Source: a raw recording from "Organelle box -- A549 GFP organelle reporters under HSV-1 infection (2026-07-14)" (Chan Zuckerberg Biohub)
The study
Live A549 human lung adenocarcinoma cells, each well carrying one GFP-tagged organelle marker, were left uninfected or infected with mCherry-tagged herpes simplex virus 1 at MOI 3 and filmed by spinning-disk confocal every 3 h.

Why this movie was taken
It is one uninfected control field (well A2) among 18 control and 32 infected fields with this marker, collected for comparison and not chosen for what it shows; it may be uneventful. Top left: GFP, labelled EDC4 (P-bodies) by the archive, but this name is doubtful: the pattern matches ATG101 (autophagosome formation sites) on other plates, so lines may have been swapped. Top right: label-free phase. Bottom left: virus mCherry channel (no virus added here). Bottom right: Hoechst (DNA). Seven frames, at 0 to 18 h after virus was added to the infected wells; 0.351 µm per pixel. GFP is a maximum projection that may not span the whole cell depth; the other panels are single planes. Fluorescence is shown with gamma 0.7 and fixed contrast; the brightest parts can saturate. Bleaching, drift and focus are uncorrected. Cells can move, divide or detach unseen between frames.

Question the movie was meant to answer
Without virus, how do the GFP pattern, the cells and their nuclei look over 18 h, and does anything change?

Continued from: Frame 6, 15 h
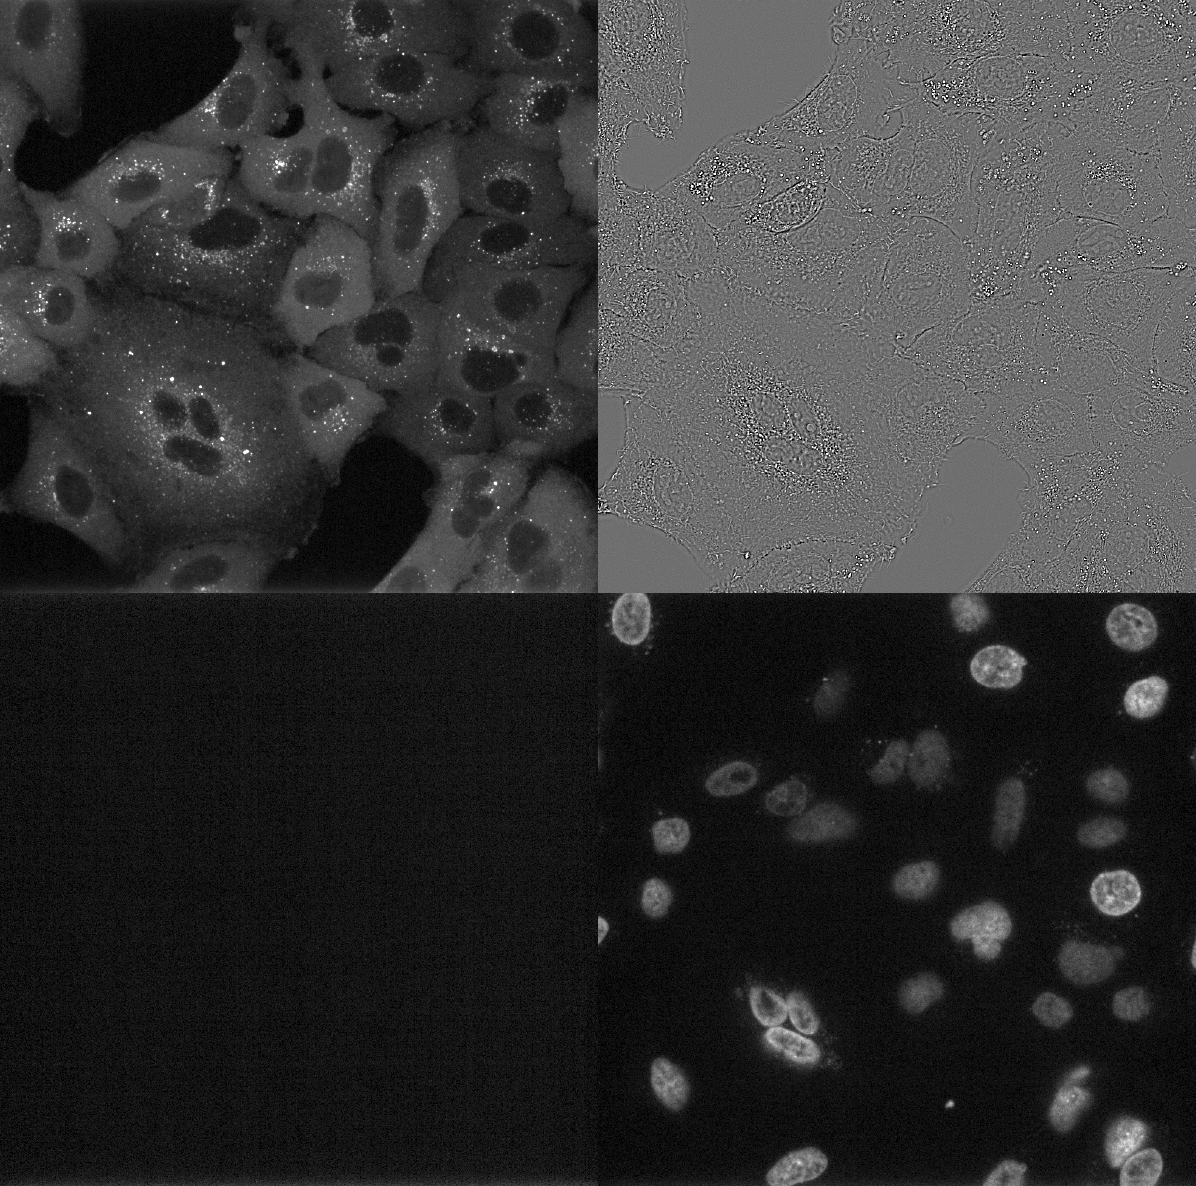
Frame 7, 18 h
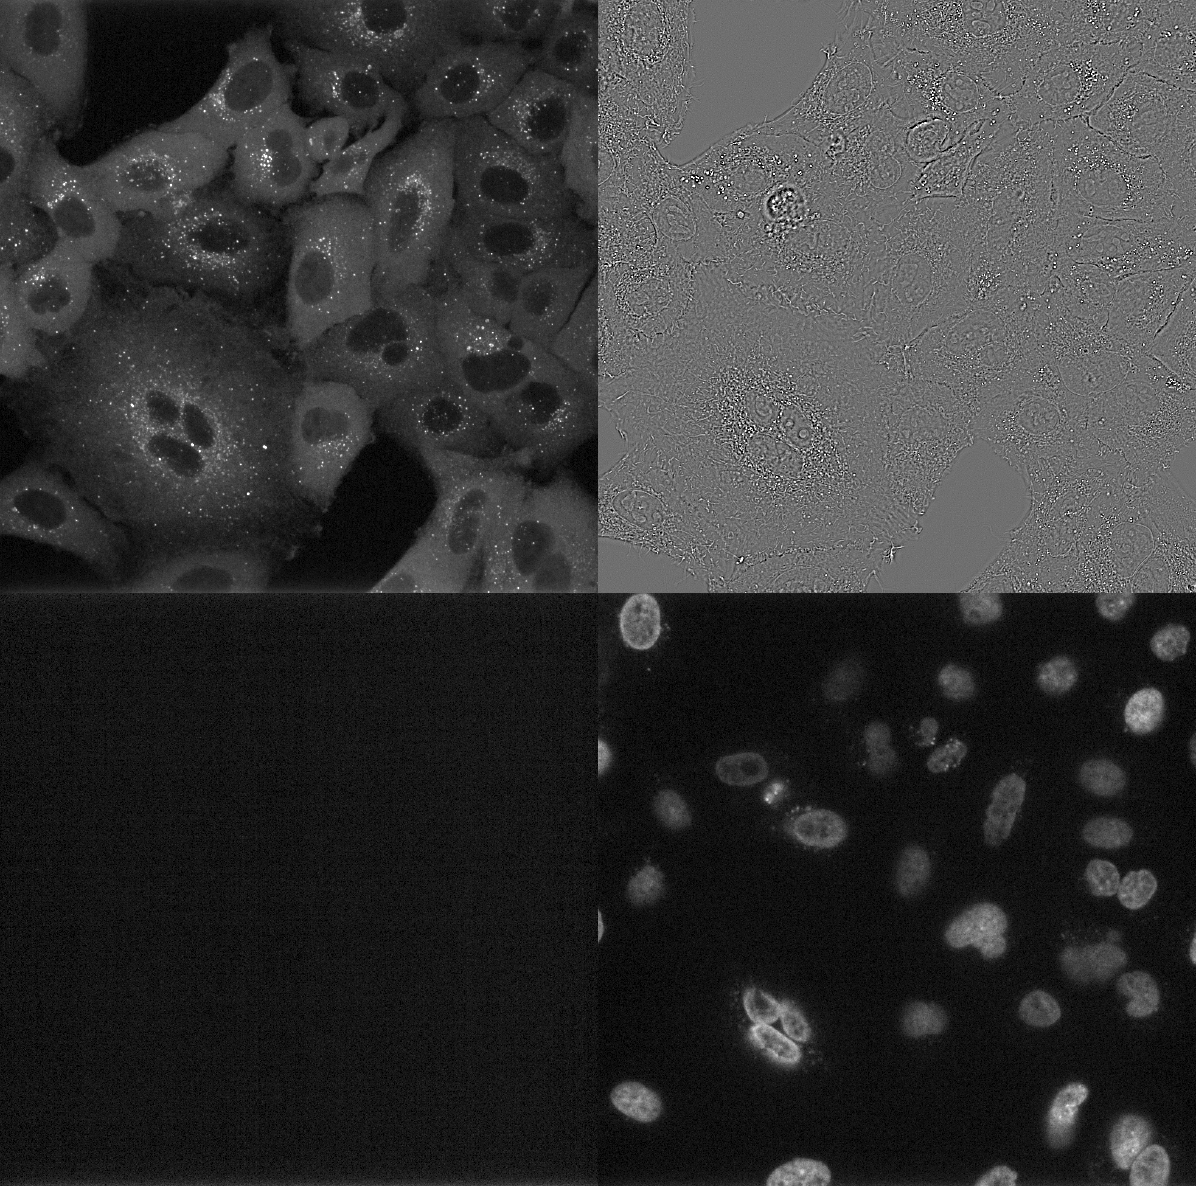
The uninfected island is still dividing at 18 h, with one probable death. On its right, a large round nucleus with coarsely textured chromatin has given way to two smaller, adjacent nuclei. In the upper group, two more large nuclei have each been replaced by a smaller pair in separate cells, so at least three divisions are very probable. Most of these daughters already carry puncta beside the nucleus.

Above the trinucleate cell, the small, refractile cell seen at 15 h has become a compact, vacuolated body with a shrunken, Hoechst-bright nucleus and almost no visible tag. It has probably died, and neighbours may be extruding or engulfing it. Nearby, one of two adjoining nuclei seems replaced by two small ones in shrunken, angular cells with few puncta. These may be new daughters still respreading, but stress or early death remains possible.

The constricted nucleus has straightened without dividing, supporting reshaping. The trinucleate cell keeps fine puncta, with fewer coarse ones. With mCherry still dark, division, puncta turnover and occasional death all form part of the virus-free baseline.

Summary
These uninfected A549 cells stay attached, crawl and divide for 18 h, and their cover of the field rises from about 63 to 88%. The tagged protein divides between a diffuse cytosolic pool, largely kept out of nuclei, and bright puncta, mostly beside or around the nucleus. Bright puncta fall by about 40% between 0 and 3 h, then their number stays roughly level to 18 h while the cells spread. Two other uninfected fields show a smaller early fall with almost steady diffuse tag, so bleaching alone does not explain it. Turnover as handling stress eases is likely, with some focus effect possible.

Migration brings the upper group against the island at 3 h and along its upper edge by 12 to 15 h. The neighbouring island is bridged at 6 h, and a nucleated cell occupies the bridge by 9 h. About ten divisions are probable: one by 6 h, two more by 9 h, one in the upper group by 12 h with its sister out of view, three by 15 h and three by 18 h. Two small angular cells at 18 h may be an eleventh. Mitosis itself was probably caught only once, at 12 h. The daughters respread, and many of their nuclei enlarge. One cell has probably died by 18 h. A trinucleate giant cell persists undivided.

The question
The movie answers this partly. Without virus, most cells keep cytosolic tag, perinuclear puncta and intact interphase nuclei, and mCherry stays dark apart from a trace on debris at 0 h. The main changes are the early loss of bright puncta, crowding and division, the last shown best by comparing 6 with 9 h and 15 with 18 h. Lobed nuclei reshape, and one nucleus shrinks and condenses at 18 h. So puncta loss, small bright nuclei or shrunken cells in infected wells need not mean infection.

After 3 h no sustained, field-wide rearrangement is seen. The diffuse tag dims by about 40% over 18 h here, but by 16% or less in the two other control fields, so this is a feature of this field, perhaps flatter or dimmer cells. One field gives no rates, and the pattern cannot decide between EDC4 and ATG101.

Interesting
1. The condensed cell at 12 h had mostly diffuse tag with a few small puncta, and its daughters had bright puncta at 15 h. P-bodies disassemble before division and reform late in cytokinesis (PMC3534667), and autophagy initiation is reported to be repressed in mitosis (PMC7138195), so either protein fits. Confidence is moderate for the change, low for the mechanism, as this is one cell. Test: image every few minutes with a chromatin marker, after confirming the tag by sequencing and co-staining for DDX6 or FIP200.

2. The trinucleate cell never divides while its neighbours do, and tag-excluding, probably DNA-containing bodies beside two other nuclei last to 18 h, one visible from 0 h and the other from 3 h. Failed cytokinesis and missegregation could explain both, with a cell-cycle arrest in the giant. Persistence is clear; the causes are guesses. Test: EdU, p21, DNA content, lamin and centromere staining.

3. The small cell above the giant is already rounded and tucked against its neighbours at 0 h, becomes refractile, carries clumped or curved tag structures through 15 h, and has condensed by 18 h. It could be a cell-in-cell death (entosis), or ordinary apoptosis with extrusion. Confidence is low. In the large cell beside it, the puncta cluster shifts from one end of the nucleus to the upper flank, the opposite flank and then the lower edge between 0 and 9 h, perhaps following the centrosome. Test: membrane-labelled z-stacks, LAMP1, centrosome and cleaved caspase-3 staining, and ROCK inhibition.

